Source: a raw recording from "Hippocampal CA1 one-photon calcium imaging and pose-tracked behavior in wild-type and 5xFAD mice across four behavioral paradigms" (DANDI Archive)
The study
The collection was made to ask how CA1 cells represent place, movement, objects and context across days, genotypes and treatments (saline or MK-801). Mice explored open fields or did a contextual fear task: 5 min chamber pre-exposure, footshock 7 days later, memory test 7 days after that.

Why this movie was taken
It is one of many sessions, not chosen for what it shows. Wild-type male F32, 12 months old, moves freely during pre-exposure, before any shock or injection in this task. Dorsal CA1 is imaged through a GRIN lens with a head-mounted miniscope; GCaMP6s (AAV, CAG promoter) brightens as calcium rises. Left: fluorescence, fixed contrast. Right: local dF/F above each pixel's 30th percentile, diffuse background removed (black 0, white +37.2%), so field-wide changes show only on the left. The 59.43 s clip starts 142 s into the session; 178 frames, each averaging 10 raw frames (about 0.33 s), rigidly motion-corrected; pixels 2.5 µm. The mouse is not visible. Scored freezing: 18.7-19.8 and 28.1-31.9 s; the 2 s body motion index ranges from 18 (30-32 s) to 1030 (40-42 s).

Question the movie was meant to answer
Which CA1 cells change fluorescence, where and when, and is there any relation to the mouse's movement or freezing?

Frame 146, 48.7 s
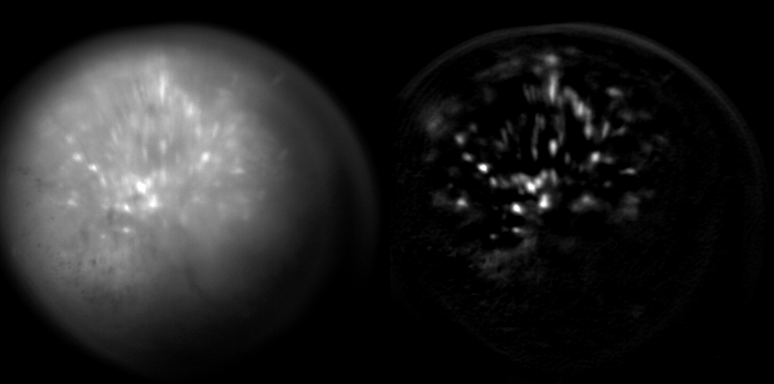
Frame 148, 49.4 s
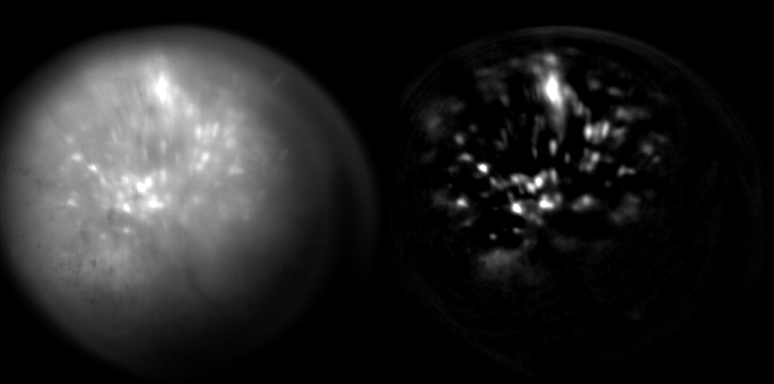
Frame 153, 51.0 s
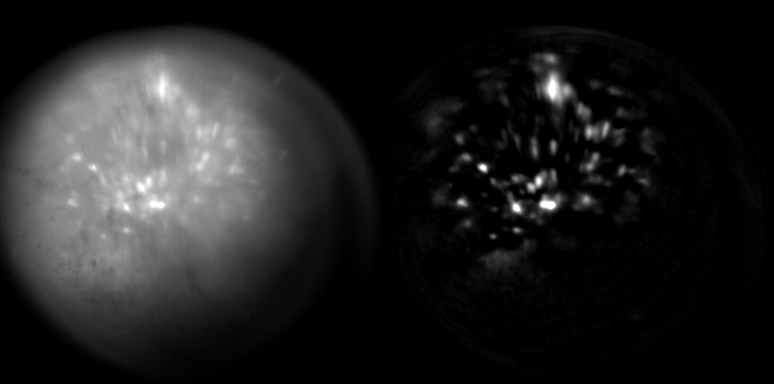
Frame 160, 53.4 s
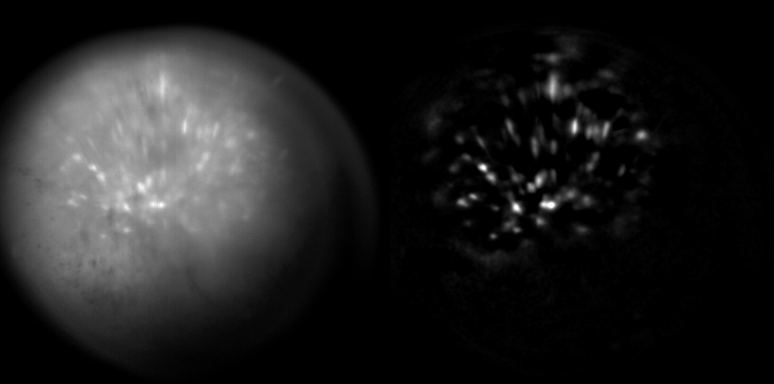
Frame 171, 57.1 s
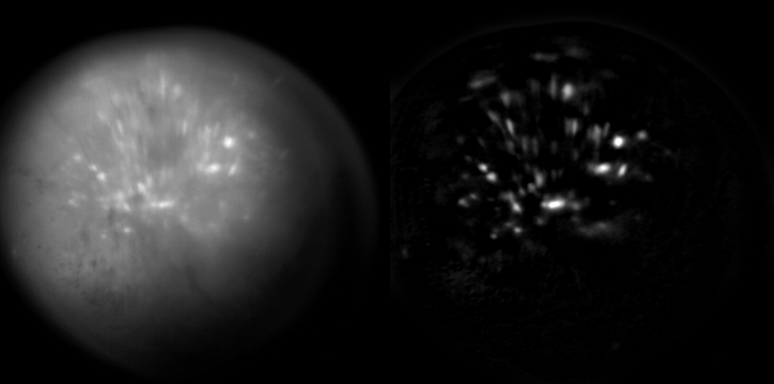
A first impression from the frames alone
Large stationary calcium surge, bigger than a soma, lasting several seconds. The frames show this site widening steeply from 48.7 s, peaking near 49.7 s, and decaying in place past 53.4 s. It is visible in unsubtracted fluorescence and covers about 4,700 µm² (summary value). It has no equal elsewhere in the clip. Staggered single-cell bursts do not explain it. Inference: it could be co-active somata and dendrites, a local neuropil event, an astrocyte calcium event (CAG is not neuron-type specific), or a non-travelling relative of the calcium microwaves reported after viral GCaMP expression. The lens-margin glow recedes while the surge grows, which argues against displacement. Out-of-focus light could still enlarge the footprint.

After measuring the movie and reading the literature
Local calcium surge rides on a hippocampal burst
In one mouse, a patch of hippocampus about a tenth of a millimetre long lit up for a few seconds just as many distant spots did, so it looks like the densest part of a shared burst; two weeks later larger glowing patches, one of which crept across the tissue, started at or near the same spot.

What could not be tested comes first: the cell type, the number of cells and the cause. The movie is display-clipped and averaged to 3 Hz, no second indicator exists, and demixing left a single 86 x 50 µm component.

The brightening itself is real. One site near the upper lens edge climbs from about 177 to 248 grey levels at 48-50 s and fades largely in place, with a half-maximum of about 117 x 66 µm and image shift of at most 0.35 pixel. Clipping hides its true height and enlarges its area; ten-frame averaging could hide propagation faster than a frame; one-photon blur could merge several cells. None of these would create the rise.

It is not solitary. Six field-wide bursts exceed chance in the clip, and the surge falls in the strongest, when 16.5% of 176 sources over 150 µm away rise together. All three episodes in which the site rises coincide with bursts, although two of six bursts leave it silent. A neighbouring patch at 45 s is two-thirds as large, and the margin glow rises with the surge, so two of the first reader's statements fail. I read it as the densest part of a synchronous burst (about 65%). Against this, the surge decays faster than the five co-active sites timed.

The same mouse fourteen days later offers a comparison. Three bright patches appear in that minute. One starts 6-21 µm from the surge after registration, closer than about 99% of active sources; the others do not coincide. It travels about 480 µm in 25 s, and a peak-time fit over 19,371 pixels gives 23.6 µm/s (R2 0.86), where the surge gives R2 0.23 over a single frame. This resembles the microwaves described with synapsin-driven AAV indicators (PMC11265795), here with CAG and in a freely moving animal. The two S3 onsets tested have no distant co-rise, unlike the surge. Their slower rise is weaker evidence, because one ordinary S3 cell was equally slow, and one distant co-rise does occur during the wave (fr 134-135).

So the wave is one probable instance in one of five mice, and the surge is probably an ordinary burst seen through a blurred, dense patch. That the two share a focus is a post hoc overlap in one animal. Large patches also rise with some bursts in F53 (3 of 4) and F41 (2 of 11); these were not examined individually. The record mentions neither event and no paper was found. Full-rate, unclipped data and the rest of both sessions are the decisive next test.

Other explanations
(a) Stationary relative or precursor of GCaMP microwaves, about 20%. For: in F32 S3 the nucleation centroids at fr 99 and 105 lie 21 and 6 µm from the surge after registration; only 0.9% and <0.5% of 214 active S1 sources lie as close. The first S3 patch (fr 73) is 83 µm away, not notable (6.5%), and a third patch starts elsewhere, so 1 of 3 S3 patches coincides. The overlap was noticed post hoc and registration correlation is only 0.65. Against: the 2 S3 onsets tested have no distant co-rise (<=3.6%) and rise in about 4 s. The rise-time argument is weak: an ordinary S3 cell took 4.88 s and the S3 source median is 1.67 s, n = 28. One distant co-rise does occur during the wave (fr 134-135, 10-12%).
(b) One out-of-focus soma or dendritic tree, about 8%. For: a thin streak pre-exists at the core. Against: size, and flanks and neighbouring patch rising together.
(c) Astrocyte or neuropil event, about 5%. CAG is not neuron-specific and no marker exists here; the 0.9 s rise locked to cells argues against astrocytes by background knowledge only.
(d) Motion, focus or illumination, <3%: shift <=0.35 px.

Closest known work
Nearest paper opened: PMC11265795 (passages read). AAV GCaMP/RCaMP under synapsin gives confined CA1 microwaves, 200-300 µm wide, 5-25 µm/s, two-photon, titre- and time-dependent. Same: the F32 S3 wave is confined and slow. Different: CAG promoter, one-photon, freely moving; half-maximum diameter 120-160 µm. The authors say other promoters are not excluded. Left as new: one probable instance with CAG in 1 of 6 movies (1 of 5 mice). The S1 surge does not travel and is burst-locked, so that paper does not report it.
PMC4770289 (passages read): kainate-evoked CA1 waves, about 1 cm/min, field-wide. Differs: drug-induced, faster, global.
PMC12517686 (not opened; abstract opening): synchronous CA1 ensembles in novel exploration, voltage imaging, 25 ms windows. Same: synchrony in a novel place; no local surge in the part seen.
PMC10998915 (not opened): GCaMP6s in dentate gyrus induces seizures.

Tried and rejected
Displacement (shift <=0.35 px). Travelling front in S1 (onset R2 0.016, peak-time R2 0.23 over one frame), whereas the same peak-time fit finds the visible S3 wave (R2 0.86, 23.6 µm/s, 19,371 px). Ring-shaped core increment: display clipping. NMF demixing: inconclusive; a first attempt failed on a library argument. Rise time as the discriminator from S3 patches: downgraded. 'Every burst recruits the site': rejected, 4 of 6. Freezing as trigger: none scored at 48-54 s; motion index 421 then 443 (metadata). Kainate-type wave: speed and extent do not match.

